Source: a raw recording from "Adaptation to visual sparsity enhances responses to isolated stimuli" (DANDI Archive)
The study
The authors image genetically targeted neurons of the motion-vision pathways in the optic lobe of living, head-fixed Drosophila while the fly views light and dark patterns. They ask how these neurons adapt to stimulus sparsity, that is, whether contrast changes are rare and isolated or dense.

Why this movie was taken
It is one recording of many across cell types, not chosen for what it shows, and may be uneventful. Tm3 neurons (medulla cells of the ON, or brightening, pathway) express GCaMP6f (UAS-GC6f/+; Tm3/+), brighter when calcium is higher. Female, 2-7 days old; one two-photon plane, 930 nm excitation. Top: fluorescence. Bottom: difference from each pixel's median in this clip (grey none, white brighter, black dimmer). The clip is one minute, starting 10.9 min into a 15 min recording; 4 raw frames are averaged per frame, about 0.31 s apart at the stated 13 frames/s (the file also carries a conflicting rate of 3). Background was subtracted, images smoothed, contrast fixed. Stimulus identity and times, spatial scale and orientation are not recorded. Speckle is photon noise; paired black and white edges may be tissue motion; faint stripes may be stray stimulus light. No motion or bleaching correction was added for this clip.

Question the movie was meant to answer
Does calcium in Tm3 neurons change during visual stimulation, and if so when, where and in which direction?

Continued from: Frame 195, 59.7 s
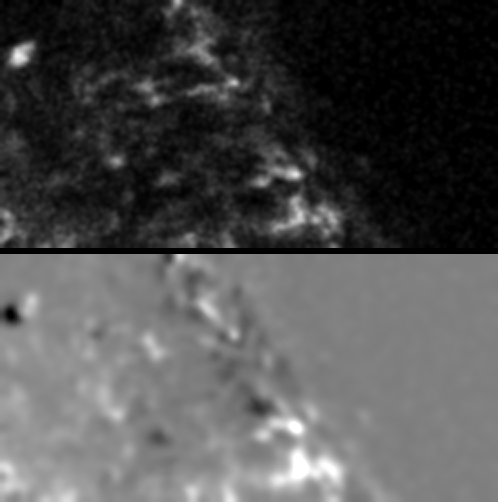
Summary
Tm3 neurons relay brightening to motion circuits. From other work, brightening lowers L1's glutamate release, so Tm3 depolarizes, admits calcium and excites cells such as T4; GABAergic inhibition also helps shape this ON response [PMC6845231]. Here GCaMP6f showed calcium repeatedly rising and falling in a band of probably columnar Tm3 arbors. An early trough gave way to a rise at 1.5-1.8 s that was nearly gone by 2.2 s. Strong band-wide responses followed around 14.5, 19.1, 26.5-28.6, 37.5 and 47.7 s, with smaller ones between, including at 35.4 and 41.2 s. Three times calcium drained, with a time constant near half a second, to a similar floor at roughly a fifth of the median (about 7-10.5, 16.9-17.8 and 22.8-24.0 s), probably rest during darkness or a pause in brightening. In most resolved responses the lower columns rose and fell about 0.3 s before the upper ones. From 46.5 s the lower columns rose to a plateau that lasted to the end; rapid flicker subsided after about 50 s, and the upper and middle columns later ebbed.

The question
Partly answered. Tm3 calcium clearly changes in both directions: the arbors are below their medians at 0.0 s, nearly dark at 8-10 s, strongly raised across the band at 14.5 s, and raised first in the lower columns at 18.8 s. Troughs and surges recur in the same processes and are largely unpaired. The bright body follows them only weakly, dimming by about a quarter in the longest pause while the arbors lost about four fifths, so motion or focus alone is unlikely to explain them. The late plateau is probably calcium too, since the lowest arbors keep the pattern they showed in earlier surges, but late changes among the sparser patches may be tissue drift. Without stimulus times, the movie cannot show that vision caused any rise, whether falls reflect darkening or adaptation, or how sparsity matters. Because medians include active periods, below-median calcium need not mean active inhibition.

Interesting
First, the order of activation was consistent: lower columns led at 1.5, 5.2, 10.8, 14.2, 18.2, 24.3, 35.1 and 40.9 s, usually by about one averaged frame, and what looked like a seesaw between upper and lower columns was largely this delay. Confidence in the delay is high. Its cause is unknown: brightening may repeatedly cross the columns in one direction, or the columns may differ in response delay. Full-field flashes should abolish the first and keep the second; mapping receptive fields would also help.

Second, the first responses after long lows were not the largest: those at 11.4, 18.5 and 24.9 s reached only about the median or modestly above it, whereas the 14.5 s surge, after a shallower trough, was much higher. Rest-dependent recovery from adaptation alone probably does not set amplitude, and summation of closely spaced responses may contribute, though unknown stimulus strength keeps confidence low. Identical flashes after varied pauses, with contrast fixed, would test this.

Third, the lowest arbors held a near-maximal, almost flicker-free level for over ten seconds although earlier responses cleared within about a second. Dense or steady local drive is the simplest explanation, with slower clearance possible. Confidence that it is calcium is moderate; alignment to the stimulus and motion-corrected volumetric imaging would test it.

